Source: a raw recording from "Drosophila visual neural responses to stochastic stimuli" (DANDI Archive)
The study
The authors manipulate ion channel expression in single neuron types of the Drosophila motion-detection circuit and ask how the timing of excitatory and inhibitory inputs sets the speed tuning of the direction-selective T4 and T5 cells.

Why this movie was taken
It is one of many recordings, from control and manipulated flies, made to measure the responses of single cell types to visual stimuli. Here a living female fly has a dominant-negative eag potassium channel in Mi1, a medulla neuron that excites T4. Mi1 carries GCaMP6f (brighter when calcium rises), imaged by two-photon microscopy (930 nm) in the optic lobe. One greyscale fluorescence panel; no structures are labelled. Visual stimuli were used in the session, but what was shown during this clip is not stored; horizontal stripes or uniform background flicker are probably stray stimulus light. The clip covers 0 to 59.69 s of an excerpt (raw frames 6321-7100 of 10105), 4 raw frames averaged per movie frame, about 0.31 s apart, assuming the stated 13 Hz. Frames appear already motion-corrected (possible black margins and jumps), are smoothed by 1 px, shown at fixed contrast and may be rotated or mirrored. Scale not recorded. The clip was not chosen for its content and may be uneventful.

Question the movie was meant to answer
Does fluorescence in Mi1 neurons change over this minute of the session, and if so where, when and how fast?

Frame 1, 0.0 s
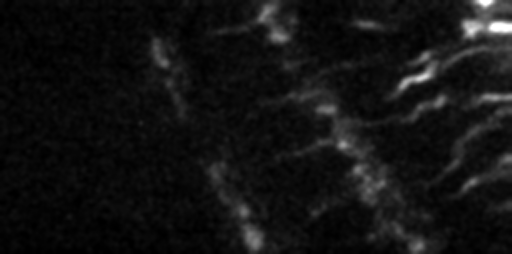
Mi1 neurons repeat once per column across the medulla, each a relay for one point in visual space. From other work, a soma in the medulla cortex sends a fibre inward and the neurite branches in layers M1, M5 and M9/10. L1, hyperpolarised by brightening, releases less glutamate onto Mi1. Relief of inhibition through glutamate-gated chloride channels, with GABA receptors contributing and the sign change spread over several synapses [PMC6845231], then lets Mi1 depolarise; calcium enters and its terminals excite T4 dendrites in M10 with acetylcholine. Eag potassium channels normally help repolarise the membrane, so the dominant-negative form could alter how large or long-lasting Mi1 responses are, and with them T4's speed tuning. GCaMP6f follows the resulting calcium, more slowly than voltage.

Here Mi1 arbors form two roughly parallel, beaded bands, each probably one medulla layer, with thin neurites running between them along the columns. Brighter, winding fibres enter from one side and probably lead from the cortex, where the most intense patches may be somata; which layers the bands represent is uncertain. The arbors carry modest, uneven signal, and some fibres outshine them. Differences in expression, focal depth and neurite thickness could explain this, so a single frame gives only a starting point and cannot tell resting from stimulated calcium.

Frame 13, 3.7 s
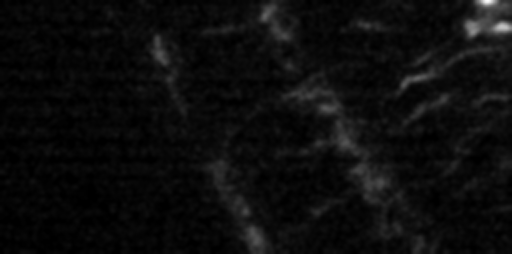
Calcium in the Mi1 arbors is probably falling late in this interval. Most stretches of both bands hold fairly steady to about 2.2 s, then lose roughly a quarter to two fifths of their signal by 3.7 s while keeping their beaded outlines. Faint horizontal stripes, probably stray stimulus light, strengthen from about 1.5 s, shortly before this loss. A change in the visual scene that withdrew drive from these neurons could produce that order, but a single coincidence cannot establish it.

The fibres leading from the presumed cortex dim more, and begin earlier. The brightest winding one loses more than half its signal over the interval, and several fainter ones sink almost into the background. GCaMP6f usually decays within about a second, so such a drawn-out decline, if it is calcium, would need slow extrusion or a gradual loss of depolarisation. Impaired eag function could prolong depolarisation, but without a control fly this remains a guess. A small focal shift is a serious alternative for the fibres, because a faint curved neurite becomes visible between the bands while other thin processes fade.

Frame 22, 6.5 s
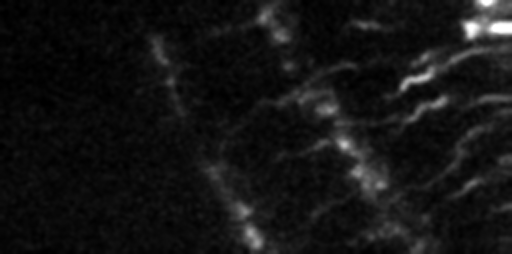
Mi1's arbors probably begin a calcium rise at the very end of this interval, after seconds in which only the cell-body fibres were swinging. From 4.0 to 6.2 s the fibres brighten and dim together, up to about twofold: they are bright at 4.0 to 4.3 s, faded by 4.9 s, at a peak by 5.5 s and dim again by 6.2 s, so the low point at 3.7 s was one trough among several. Most arbor stretches stay low throughout, though the nearer band's lower part follows the fibres. Synaptic drive should act first on the arbors, so small brain movements through the focal plane are the likelier cause of the fibre swings.

At 6.5 s the stripes weaken and both bands gain at least half again within 0.3 s. A compact spot in the nearer band, where a neurite leaves it inward, more than doubles. Depolarisation following a stimulus change would suit this speed, although the fibres and presumed somata rebound at the same moment, so focus may contribute. A faint process now links a cortical fibre to the nearer band, supporting the idea that these fibres are Mi1 neurites entering the medulla.

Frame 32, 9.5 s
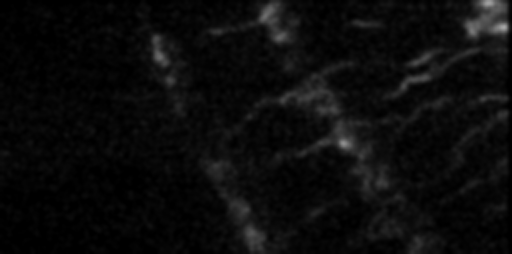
The Mi1 arbors respond together, with a peak near 6.8 s that relaxes to a lower, raised level. Both bands, the bridging neurites and the fibres gain, but the compact spot and the neurite running inward from it gain most, the spot reaching about four times its level at 6.2 s. It falls to about half of that peak by 8.0 s and then holds near twice its earlier level to 9.2 s, while the stripes remain weak. In other work, Mi1 imaged with GCaMP6f answered a 5 s full-field ON flash with a transient that decayed to a plateau within 2 s [PMC6845231], and this course is similar. The stimulus here is unknown, so the match is suggestive.

Movement overlies the response. After a partial recovery at 8.6 s, the cortical fibres drop to their faintest of this interval by 9.5 s, the presumed somata dim and change outline, and most arbors dim less. Calcium alone would not reshape the somata, and a dark margin from 8.9 s shows that the brain image was shifted for motion correction. The dip at 9.5 s is therefore more likely a change of focus than the end of the response.

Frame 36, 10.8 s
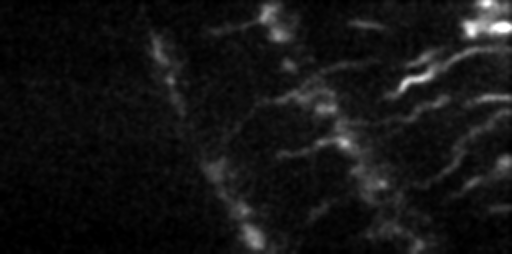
Mi1's cell-body fibres, presumed somata and arbors all regain signal, as expected if the tissue returns to focus after the dip at 9.5 s. The brightest winding fibre recovers about half of its gain by 9.8 s and the rest by 10.8 s, roughly a threefold change. Its fainter neighbours follow, and a rounded profile, perhaps a soma or a fibre seen end-on, emerges among them.

Both arbor bands gain too, by about a third to three quarters, and the inward neurite sharpens most of the processes between them. In insect neurons the soma usually hangs off the main signalling path on a thin fibre, so new synaptic drive should raise calcium first and most strongly in the arbors. Here the fibres gain more, and the arbors mainly return to their levels of about 9 s. With the stripes still weak, this suggests that the raised arbor calcium seen since 6.8 s was still present and had only been hidden by movement.

A calcium rise confined to somata and fibres, perhaps through their own voltage-gated channels, is not excluded. Nothing here isolates an effect of the eag manipulation.

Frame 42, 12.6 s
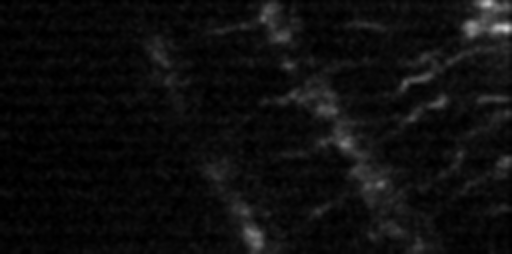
Calcium in the Mi1 arbors probably falls again as the stimulus changes. The stripes return abruptly at 11.4 s and stay strong to 12.6 s, and over that time most of the arbor signal declines: the upper stretch of the farther band loses more than half, and the upper nearer band, the compact spot and the farther band's lower stretch lose roughly a third to a half. Only the nearer band's lower stretch changes little. This is the second time that the arbors have dimmed soon after the stripes strengthened, and they brightened when the stripes weakened at 6.5 s. If the stripes are stimulus light, a simple brightening should excite an ON cell, so what the stripes say about the scene in front of these columns is unclear.

The cell-body fibres do not share one course. The brightest fades in steps from 10.8 s, whereas the one beside it dips at 11.4 s, climbs above its starting level by 12.0 s, then falls by 12.6 s. Each fibre probably belongs to a different column's Mi1, so separate calcium histories are possible, but tissue tilting through the focal plane would also bring one fibre in as another leaves.

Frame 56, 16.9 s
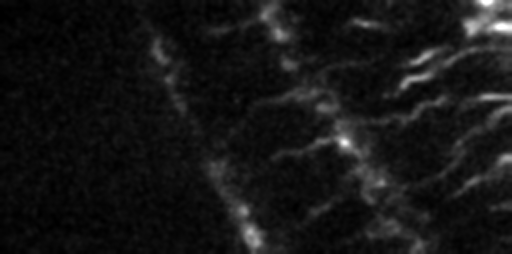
Signal rises abruptly across most Mi1 compartments between 16.3 and 16.9 s, just as the stripes disappear, and a shared calcium rise is now the best reading for the arbors. Cell-body fibres, presumed somata, bridging neurites and both arbor bands all gain. The strongest change is again the compact spot in the nearer band where a bridging neurite joins it, which about doubles, possibly because that column's Mi1 responds most. A rise within about 0.6 s suits GCaMP6f following depolarisation, and the arbors stayed low while the stripes lasted, from 11.4 to 16.0 s. The step near 6.5 s had the same order, so a repeating stimulus is plausible.

Focus still contributes. The middle cell-body fibre peaks near 15 s, fades by 16.3 s and stays below that peak at 16.9 s, yet a stretch linking it to the nearer band now appears. Lower fibres had dimmed as it peaked, and neither change has a counterpart in most of the arbors, so different parts of the tissue were probably entering and leaving the plane. Whether the signal outlasts this moment is unknown.

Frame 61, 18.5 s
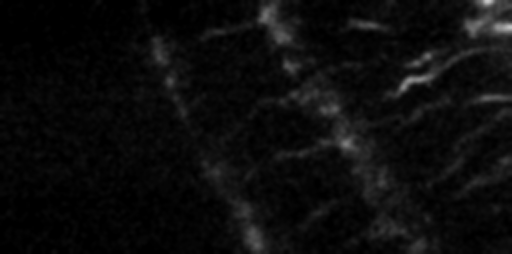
Mi1's arbors lose the peak reached at 16.9 to 17.2 s but not, at first, the whole gain. The compact spot stays bright through 17.2 s, then falls sharply by 17.5 s and holds at nearly twice its level before the step until 18.2 s; the upper stretches of both bands remain raised as well. GCaMP6f decaying after a brief depolarisation to a smaller maintained one could look like this, much as it did after 6.8 s, and the stripes stay weak.

At 18.5 s the arbors and fibres dim together, and this argues for movement. Several cell-body fibres had faded by 17.8 s and rebounded at 18.2 s, and at 18.5 s the neurite bridging inward from the spot is dimmer near the arbor but traceable farther toward the other band. The uppermost bridging neurite is also clear, while the middle cell-body fibre loses its visible link to the nearer band. Falling calcium alone should not reveal new stretches of neurite, so focus probably produced the last dip and may have added to the earlier rise.

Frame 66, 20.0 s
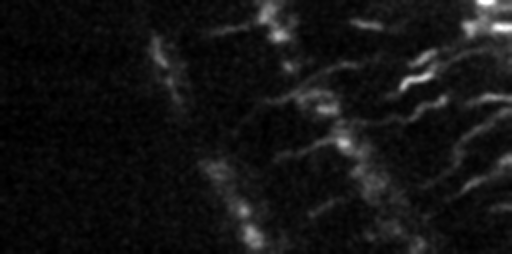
Mi1 neurites and arbors regain signal together over this interval, so the raised arbor level since 16.9 s probably continued beneath the dip at 18.5 s. Both bands and the compact spot gain by about half to nine tenths by 20.0 s, while the stripes stay weak. The cell-body fibres gain by a similar or greater amount. A return to focus would produce this shared recovery more simply than a second response, since there is no sharp transient.

The best evidence for movement lies within single fibres. The brightest winding fibre's stretch nearest the medulla ends much brighter at 20.0 s, while its outer, cortical stretch dips at 19.4 s and gains far less. Calcium can differ along a neurite, but a fibre tilting through the focal plane explains this more simply. The middle fibre regains its link to the nearer arbor band. A second process, clearest at 20.0 s, runs from the cortex side through that band and onward, as expected of a Mi1 neurite crossing medulla layers. The neurite inward of the compact spot, however, loses its far stretch even as the spot brightens.

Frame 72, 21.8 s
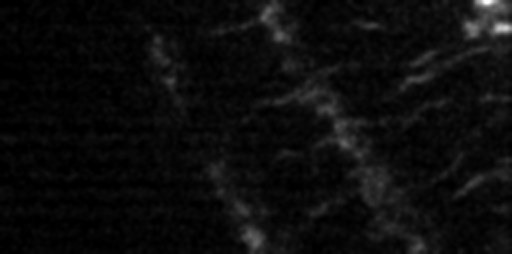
Calcium in the Mi1 arbors probably drops as the stripes return at 21.5 s. The compact spot and both bands hold a raised level to about 21.2 s, then lose roughly a third to a half by 21.8 s, a pace that GCaMP6f could follow. The stripes have now strengthened near 1.5 to 2, 11.4 and 21.5 s and weakened near 6.5 and 16.3 s, an alternation of about 5 s each way, and the arbors have changed at every turn. A repeating visual stimulus is the simplest cause. Brightening alone should excite Mi1, an ON cell, so the fall would need local darkening or surround inhibition, or the stripes may not report brightness at these columns.

The cell-body fibres fall further, the brightest and the middle one by about two thirds, and several are barely traceable at 21.8 s. Synaptic withdrawal should show most in the arbors, and the neurite inward of the compact spot breaks into separate pieces while the bridging neurite above it stays clear beside the nearer band. Tissue slipping out of the focal plane therefore probably adds to the drop.

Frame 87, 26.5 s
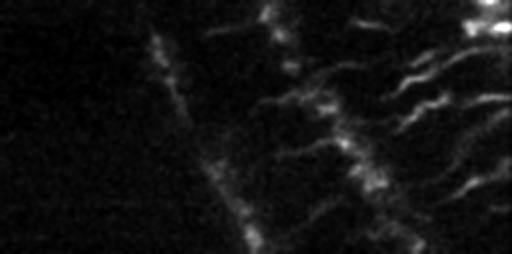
Signal rises across nearly all Mi1 compartments between 25.8 and 26.5 s as the stripes begin to weaken, the third such step at about 10 s spacing. Both arbor bands, bridging neurites, cell-body fibres and presumed somata brighten. In the nearer band the gain includes the spot where a bridging neurite joins it, which roughly doubles. Depolarisation locked to a repeating stimulus now explains the arbor steps better than chance movement, though beads and thin processes also sharpen and a fine strand appears along the farther band, so better focus may add to this one.

Before that, with the stripes strong, most of the arbors stay low while neighbouring fibres follow different courses. The brightest winding fibre's inner stretch climbs to a sharp peak at 23.7 s and fades by 24.9 s. The middle fibre instead gains to about 24.6 s, dips, and is bright again by 26.2 s. Most of the arbors show no matching rise, so tilt through the focal plane fits the fibre changes better than synaptic drive. Two sources thus separate here: fibres that wander with focus, and arbors that change with the stimulus cycle.

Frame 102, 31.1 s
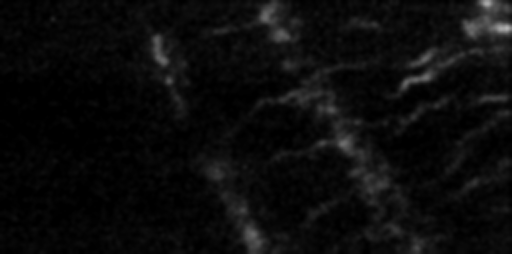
The Mi1 arbors peak near 26.8 s and then stay, on average, above their earlier level while the stripes remain weak, again a transient followed by a lower maintained signal. The middle cell-body fibre loses about half its signal by 27.1 s and is fainter still at 28.0 s, while its brightest neighbour keeps most of its own. The candidate spot in the nearer band stays bright at 27.1 s, fades by 28.0 s and rises again at 28.6 s; the upper farther band remains raised for most of the interval. The maintained part is smaller than after 6.8 s, so the response may vary from cycle to cycle.

Shared swings run on top of it. The fibres, presumed somata and both arbor bands rebound together at 30.2 to 30.5 s, then fall by 31.1 s with no change in the stripes. As they dim, the curved neurite leaving the nearer band becomes clearer, and so does a process joining that band from the cortex side. Falling calcium should not reveal these, so movement through the focal plane probably causes these swings, showing different parts of Mi1's columnar path in turn.

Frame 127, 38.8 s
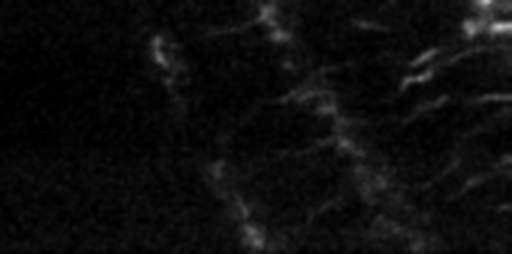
Mi1's arbors run through another half-cycle here: low while the stripes are strong, from 31.4 to 36.3 s, then up sharply as they weaken. Between 36.3 and 36.9 s both bands, the bridging neurites and the candidate spot brighten, the spot about doubling. Many fibres brighten too, the middle one regains its link to the nearer band and the curved neurite reaches the farther one, so focus shares the step, but it arrives about 10 s after the last. The gain is less lasting than before: the spot has largely faded by 37.8 s, the upper stretches hold to about 38.2 s, and all are dim at 38.8 s although the stripes are still weak. Movement may cut it short, or that column may respond more briefly this time.

During the striped period the fibres go their own way. The brightest winding fibre and the short process near the presumed somata gain by 33.5 s and stay bright to about 35 s, while the upper stretches of both arbor bands fade. By 36.3 s the winding fibre's inner stretch has lost well over half its signal, yet its outer stretch remains continuous. Tilt through the focal plane explains fibres brightening while arbors fade better than one calcium change could.

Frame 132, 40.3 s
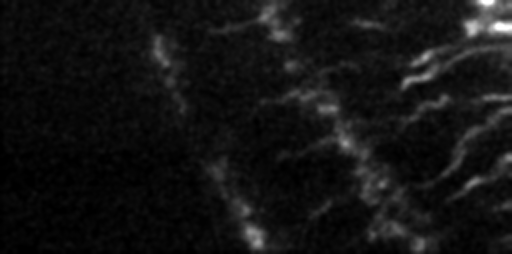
Mi1 regains signal in most compartments from 39.1 s without any change in the stripes, which stay weak, so this recovery from the dip at 38.8 s is probably mainly a return to focus. The cell-body fibres lead and most arbor stretches follow, the reverse of what synaptic drive should produce. The brightest winding fibre is at its strongest by 39.1 s, while both arbor bands gain mainly by 39.4 to 39.7 s, along with the bridging neurites. With 0.3 s sampling, this order is suggestive rather than decisive.

The neurites then diverge. The brightest fibre's inner stretch and the outer piece of the fibre below it ease down, whereas a lower winding fibre, nearly lost at 38.8 s, stays continuous through 40.3 s, reaching toward the nearer band. That band's lower stretch resolves into beaded, looped branches as the curved neurites leaving its middle shorten. One column's Mi1 could hold calcium longer, and weakened eag repolarisation might favour that, but the newly traceable fibre and sharper branches suit a shift in focal plane better. The candidate spot climbs back to about twice its level in the dip, without the sharp peak seen when the stripes weaken.

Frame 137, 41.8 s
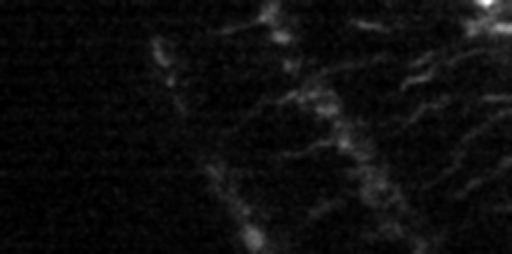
Calcium in the Mi1 arbors probably falls with the return of the stripes at 41.5 s, after a last broad gain. At 40.6 s both bands, the candidate spot, the bridging neurites and nearly all fibres brighten together while the stripes are still weak, so better focus is the likelier cause of that gain. The arbors stay bright to 41.2 s, then lose between a quarter and a half by 41.8 s, the spot about half. The stripes have now strengthened at about 11.4, 21.5, 31.4 and 41.5 s, and arbor signal has dropped after each, so a visual stimulus repeating every 10 s or so is the best explanation. Withdrawal of excitation at these columns would suit GCaMP6f's speed.

The cell-body fibres fall further. The brightest winding fibre's inner stretch loses about three quarters and the middle fibre about two thirds within 0.6 s, and the presumed somata dim too. Synaptic input should act most in the arbors, and the curved neurite leaving the nearer band reaches farther inward at 41.8 s than at 41.5 s, so focal movement probably adds to the drop. The lower winding fibre had already been weakening since 40.6 s.

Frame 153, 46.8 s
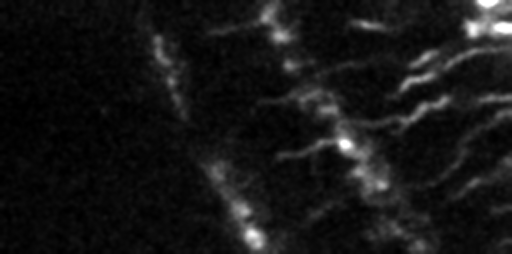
Mi1's arbors brighten strongly between 46.2 and 46.8 s, as the stripes weaken, in a response as large as the one at 6.8 s. The gain includes both arbor bands, and the candidate spot more than triples, from faint to the brightest point of the nearer band, with its inward neurite. The middle cell-body fibre gains by only about a third, so the change is greatest where synaptic drive should act. Steps at about 6.5, 16.3, 26.5, 36.6 and 46.5 s have each accompanied weakening of the stripes, so calcium following a stimulus that repeats every 10 s is now the likeliest cause. Why an ON cell should rise as stray light weakens remains unexplained; the light reaching these columns may change differently.

Under the stripes, the reverse pattern appears: the brightest winding fibre and the middle fibre climb by 43.4 s and hold to 44.3 s, then the winding one fades more, while the arbors gain only locally, in the nearer band's lower stretch. That still looks like focal movement. Beads also sharpen at 46.8 s and the middle fibre's link to the nearer band becomes continuous, so focus may contribute to the step without accounting for its timing.

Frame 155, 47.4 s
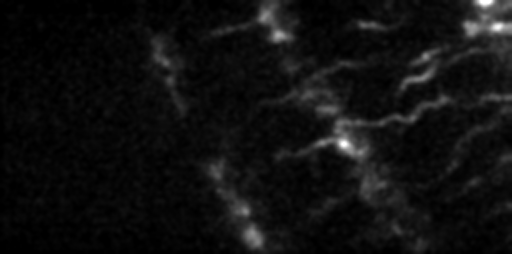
The broad Mi1 brightening at 46.8 s is already decaying within 0.6 s, a pace that suits GCaMP6f after a brief depolarisation. Both arbor bands lose signal, the lower stretch of the nearer one most, about half, and the brightest winding fibre drops by roughly a third along both its inner and outer parts between 47.1 and 47.4 s. The candidate spot and its inward neurite hold through 47.1 s and dim only modestly by 47.4 s, outlasting their surroundings as they did near 17.2 s. That column's Mi1 may clear calcium more slowly, and weakened eag repolarisation could contribute, though this is a guess.

The middle fibre's inner stretch is strongest at 47.1 s and stays traceable to the nearer band just beside the spot. This link, the spot and the inward neurite have risen together at each step of the cycle, so its appearance may show calcium entering one Mi1 as much as a change of focus; the fibre's outer part follows them poorly. Together they probably trace one Mi1 from its cortical side through its column. A process crossing the nearer band farther up also grows clearer, so some focal movement is still likely.

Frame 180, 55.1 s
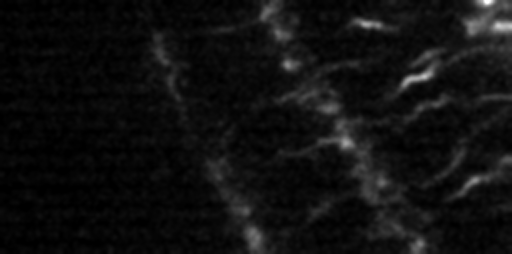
Mi1's arbors decay from the 46.8 s peak to a lower raised level, then fall when the stripes return at 51.4 s. The candidate spot fades by more than half by 49.8 s but mostly stays above its earlier striped level until 51.4 s. It then loses about two fifths within 0.6 s and reaches its faintest near 53.8 s, when both arbor bands are dim too. A transient with a weaker maintained phase, ended by a stimulus change, explains this better than slow calcium clearance. A gain at 50.2 s that spans fibres as well as arbors, between dips at 49.5 and 50.8 s, is probably movement.

The cell-body fibres do not share this course. The brightest winding fibre gains by 48.6 s as the spot fades, and it and the middle fibre's outer stretch are bright again at 53.8 s, near the arbors' low point. The middle fibre's inner link weakens along with the spot.

By 54.5 to 55.1 s the spot, a bead farther up the nearer band and several fibres gain although the stripes are strong. A lower fibre brightens most and the farther band's upper stretch barely joins in, so focus is likelier than a new response.

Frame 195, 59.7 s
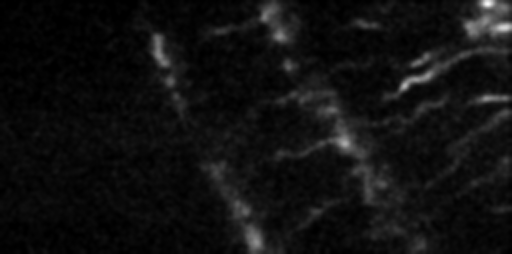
Mi1 again brightens across both arbor bands, bridging neurites and cell-body fibres between 56.0 and 56.6 s, the sixth such step at about 10 s spacing, as the stripes fade. The candidate spot rises most clearly, to about twice its level by 56.9 s, holds much of its signal at 57.2 s, is dimmer by 58.2 s and then stays moderately raised to the end. A transient relaxing to a lower maintained level fits GCaMP6f following stimulus-driven depolarisation, as in other work on Mi1 [PMC6845231]. The response comes as the stray light weakens, so if the stripes measure brightness its sign is not that expected of an ON cell; the stimulus seen by these columns may differ from what the stripes show.

Later, the farther band's upper stretch strengthens while the lower cell-body fibre and the nearer band's lower end fade, and the winding fibre rebounds at 59.7 s. Such opposite changes favour focal tilt. The minute therefore shows arbor calcium that probably follows a repeating stimulus, mixed with movement that dominates the fibres, but no demonstrable eag effect.

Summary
Mi1 neurons relay brightness increases, column by column, to T4. From other work, light relieves inhibition that depends on L1's glutamate, with GABA receptors contributing [PMC6845231]; Mi1 depolarises and calcium enters, which GCaMP6f reports. Eag channels normally help repolarise the membrane.

Here Mi1 arbors form two beaded bands, probably medulla layers, joined by columnar neurites and reached by fibres from presumed cortical somata. Faint stripes, probably stray stimulus light, alternate between strong and weak about every 5 s. Each time they weaken, near 6.5, 16.3, 26.5, 36.6, 46.5 and 56.6 s, both arbor bands brighten within about 0.3–0.6 s, and they are dimmer while the stripes are strong. In most cycles a sharp peak relaxes within a second or two to a smaller gain that lasts, with dips, until near the next stripe period; the 36.6 s gain faded sooner. The cell-body fibres share the steps less and swing irregularly in between. Neighbouring fibres, and stretches of one fibre, often change oppositely, so focal movement probably dominates there. At 59.7 s the layout resembles that at 0 s.

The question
Yes. Mi1 fluorescence changes throughout the minute, and in the arbors it follows a 10 s cycle. Mean arbor signal is about 1.1–1.3 times its average in the five full weak-stripe periods and about 0.75–0.95 times in the striped ones. The candidate spot in the nearer band, with its inward neurite and the fibre link beside it, changes most: it rose about fourfold by 6.8 s and more than threefold between 46.2 and 46.8 s. Calcium driven by a repeating stimulus is the likeliest cause, because the dark background does not change with the cycle. Stimulus-locked movement is not fully excluded. The fibres vary just as strongly but mostly off the cycle, losing half to three quarters of their signal in some dips; compare 41.2 with 41.8 s. I saw no lasting trend across the minute, and one manipulated fly cannot reveal an eag effect.

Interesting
First, the arbors brighten as the stray light weakens, although Mi1 is an ON cell. The same 10 s alternation occurs in five other clips from this study. Mi1 rises as the stripes weaken in three, including one control and another clip of this fly, and as they strengthen in two, one control and one manipulated. The sign may depend on what these columns see. Confidence is high for the cycle and low for the cause of its sign. Mapping each column's receptive field against the stored stimulus would settle it.

Second, the peak followed by a weaker maintained signal resembles the reported Mi1 response to 5 s full-field flashes, a transient that decays to a plateau within 2 s [PMC6845231]. Whether weakened eag changes the peak, the decay or the plateau cannot be judged here, where step size varies from cycle to cycle. Confidence in the resemblance is moderate. Comparing decay and plateau across many columns in control and manipulated flies, then with voltage imaging, would test it.

Third, arbors and cell-body fibres diverge, as at 33.5–36.3 and 42–46 s. The soma probably hangs off the main signalling path, so fibres may carry less of the response, but focal tilt is likelier to cause their swings. Confidence in compartmental calcium is low. Fast volumetric imaging of single labelled Mi1 cells, with a calcium-insensitive red marker, would decide.

